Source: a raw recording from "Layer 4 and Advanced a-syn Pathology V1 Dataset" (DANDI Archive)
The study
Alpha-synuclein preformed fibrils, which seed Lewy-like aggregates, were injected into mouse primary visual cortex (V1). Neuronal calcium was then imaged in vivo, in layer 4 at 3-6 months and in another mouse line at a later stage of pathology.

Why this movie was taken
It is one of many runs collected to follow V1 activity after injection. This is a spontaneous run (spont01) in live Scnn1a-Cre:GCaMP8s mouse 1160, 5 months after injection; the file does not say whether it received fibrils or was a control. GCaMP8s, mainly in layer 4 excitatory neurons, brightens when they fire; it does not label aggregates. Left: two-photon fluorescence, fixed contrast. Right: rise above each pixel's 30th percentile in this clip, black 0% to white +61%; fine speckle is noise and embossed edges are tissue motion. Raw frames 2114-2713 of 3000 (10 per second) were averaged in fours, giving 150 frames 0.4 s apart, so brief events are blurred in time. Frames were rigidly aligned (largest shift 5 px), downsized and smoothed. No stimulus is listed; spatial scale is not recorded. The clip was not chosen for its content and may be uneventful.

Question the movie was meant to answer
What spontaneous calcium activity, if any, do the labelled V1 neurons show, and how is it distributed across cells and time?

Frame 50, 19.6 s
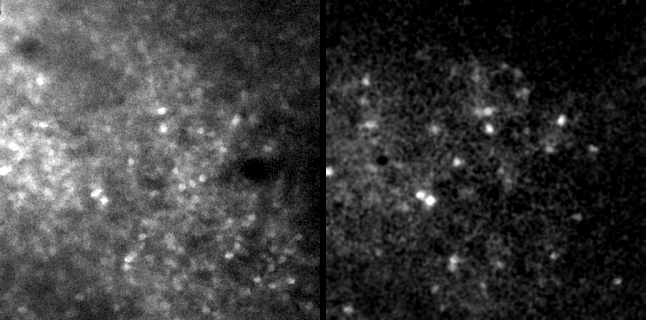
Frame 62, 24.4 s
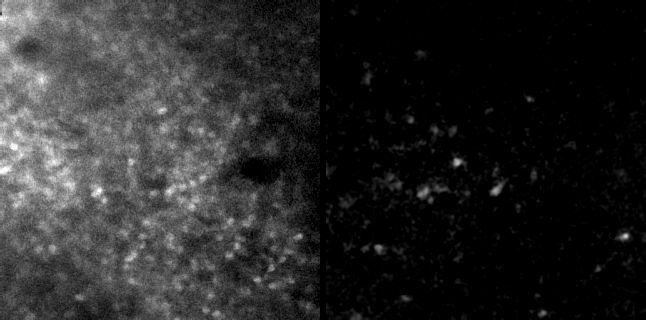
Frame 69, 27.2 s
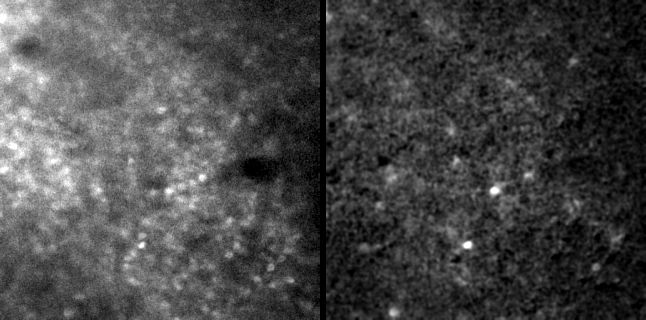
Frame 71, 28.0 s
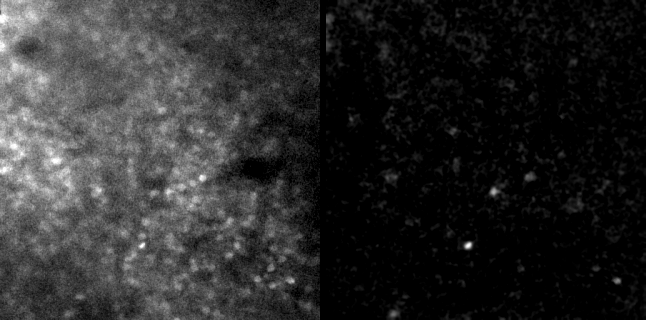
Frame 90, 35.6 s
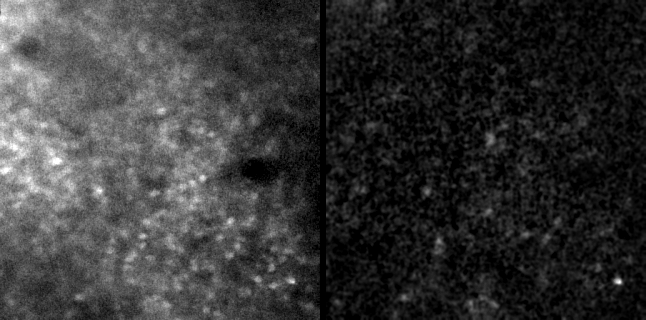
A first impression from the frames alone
A recurring co-active group switches on about 4 s before each visible tissue movement and is mostly quiet after it. Frames: the left-centre pair joins a scattered recruitment at 16.8-17.6 s, and blur or movement is noted from about 21.2 s. It joins another at 45.6 s, and the field is displaced at 49.2 s. The pair drops after each movement. The site above the vessel takes part both times, at about 17.6 s and again by 47.6 s. One left-side site active at 15-20 s appears to be the same one that jumps at 45.6 s. Knowledge: arousal changes can precede locomotion in mice, and they alter V1 activity. Inference: this could be a small arousal-related or pre-movement assembly. The order within the pair is not fixed, which suggests shared recruitment and not a rigid sequence. There are only two episodes, so chance is a serious alternative.

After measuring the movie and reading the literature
Five visual cells co-fire before two brain movements
In one mouse's visual cortex, the same five of about 150 active cells brightened together for several seconds before two of three tissue movements, but were not seen to do so at the third, and three other recordings showed no clear equivalent, so a real warning of movement cannot be told from chance.

The decisive test, averaging this group around every movement in all 3000 raw frames with pupil or running records, cannot be run here; what follows rests on two usable events in a 60 s excerpt.

Labelled cells in this V1 field fire sparsely. About 7% of active-cell ROIs are raised at any time, and different cells take turns, staying bright for several seconds. Against that background, five of 149 ROIs are raised before two of the three tissue movements: the left-centre pair, one left-side cell, the cell above the vessel and a fifth the reader did not name. At least three are on together at frames 44-58 and 114-122, about 4 s before movement, and otherwise only at 100-101.

This is not a display effect: the cells are compact in averaged fluorescence and survive local normalisation. It is unlikely to be a focus shift at onset, because structure outside active cells is steady then and changes during the jolts. The switching-off coincides with the jolts, so focus could contribute to that half of the claim (inference).

Is the link to movement more than chance? Evidence is mixed. In favour, five shared cells in those two windows never arose in 1000 independent shuffles, and 0.16% of well-separated window pairs reach it. Against, sharing of five somewhere in the clip arises in 42% of shuffles, so the recurrence itself is ordinary and only its placement is notable. The windows after movements one and two also share five cells. Whole-population similarity is modest (r=0.23, 90th percentile). At the first movement four of five cells are dark at frame 1 and after, though any earlier activity is cut off. The vessel cell stays raised after the last movement and jumps at frame 144 without one. Individual leads run from about 3.6 to 10 s.

Other movies do not rescue it. In none of three with two separable movements is there a clear repeat: 6 of 341, 0 of 66 and 0 of 247 cells were active before both, the first not unusual for its movie. The same mouse's other movies show different fields, so these cells cannot be retested.

Cortical activity seconds before self-initiated movement is established at area level (PMC9671502), neuromodulatory axons rise before walking, and recurring ensembles in visual cortex are known (abstract). A true effect would be a cell-level case of these.

Seen: a five-cell group brightening together before two movements. Untested: cause, arousal, generality, and any link to alpha-synuclein, since injection status is unknown. Coincidence is the likeliest reading.

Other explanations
1. Arousal or unseen facial/whisker movement before the tissue jolt recruits these cells. ~23%. For: the timing in two episodes; whisking and ACh/NA axon activity rise before walking (PMC10238096). Against: first movement, no clear repeat elsewhere. The needed test (pupil, face, running, or all 3000 frames) cannot be run.

2. Slow axial shift bringing cells into focus. ~4% for the onsets. Against: structure outside active cells is steady at onset (masked correlation 0.961-0.964 at frames 44-49; 0.957-0.963 at 115-117), and the same measure falls to 0.945-0.954 during both jolts. Caveats: frame 109 dips to 0.955 without a jolt, and a small fall at 51-55 (0.956-0.959) may mean movement began before the lateral shift, shortening the lead. The 'drop' at 58-59 and 124-126 coincides with movement, so focus may contribute to it.

3. Display or global brightness artefact. <2%: cells survive local normalisation and are compact in averaged fluorescence.

4. Shared visual or eye-movement input. ~6%; not testable, no stimulus listed.

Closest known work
Nearest opened: PMC9671502 (opened by search words). Widefield calcium across mouse cortex predicts self-initiated lever pulls 3-5 s ahead, and limb movements are decodable a few seconds ahead. Same: activity seconds before movement. Differs: area-level signals, many trials, trained task; visual cortex was the latest-decoding area. Left as new, if real: single layer 4 V1 cells repeating before spontaneous movement.

PMC10238096 (opened by search words): cholinergic and noradrenergic axons rise before walking, with whisking. Same: state change before gross movement. Differs: neuromodulatory axons, behaviour recorded.

PMC5030095 (opened by search words): layer 4 locomotion responses resemble layer 2/3; excitatory cells are largely unresponsive in darkness. Differs: not about pre-movement groups.

PMC8376248 (abstract only): ensembles in awake visual cortex layer 2/3 recur, some for weeks. Same: recurring co-active groups. Differs: layer, many sessions, no movement lead.

PMC8643497 (opened by search words): fibril-seeded mice show raised spontaneous and whisking-linked activity in S1. Differs: striatal seeding, S1, controls present.

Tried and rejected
Right-panel values as activity: rejected, because global brightness swings move all pixels together. First registration script failed on an argument; rerun. Unmasked template correlation as a movement measure: rejected because it falls with cell activity (0.935 at frame 115 against 0.957 masked). Shifts as black borders: none, borders are replicated. Field matching to the same mouse's other movies: no match. Cells higher after both movements: 2 in the main clip (not unusual), 8 in other6 (null mean 0.3, none of the null as high), which could be a movement response or focus change and was not pursued. Earlier wording that three cells co-activate through frames 97-104: narrowed to 100-101.

Processing: averaging four raw frames blurs timing by ~0.4 s and may merge transients into plateaus, but cannot create leads of 3-9 s. The 600-of-3000-frame excerpt matters more: it cuts off the lead-in to the first movement and leaves two usable events. Alignment leaves only sub-pixel residuals.

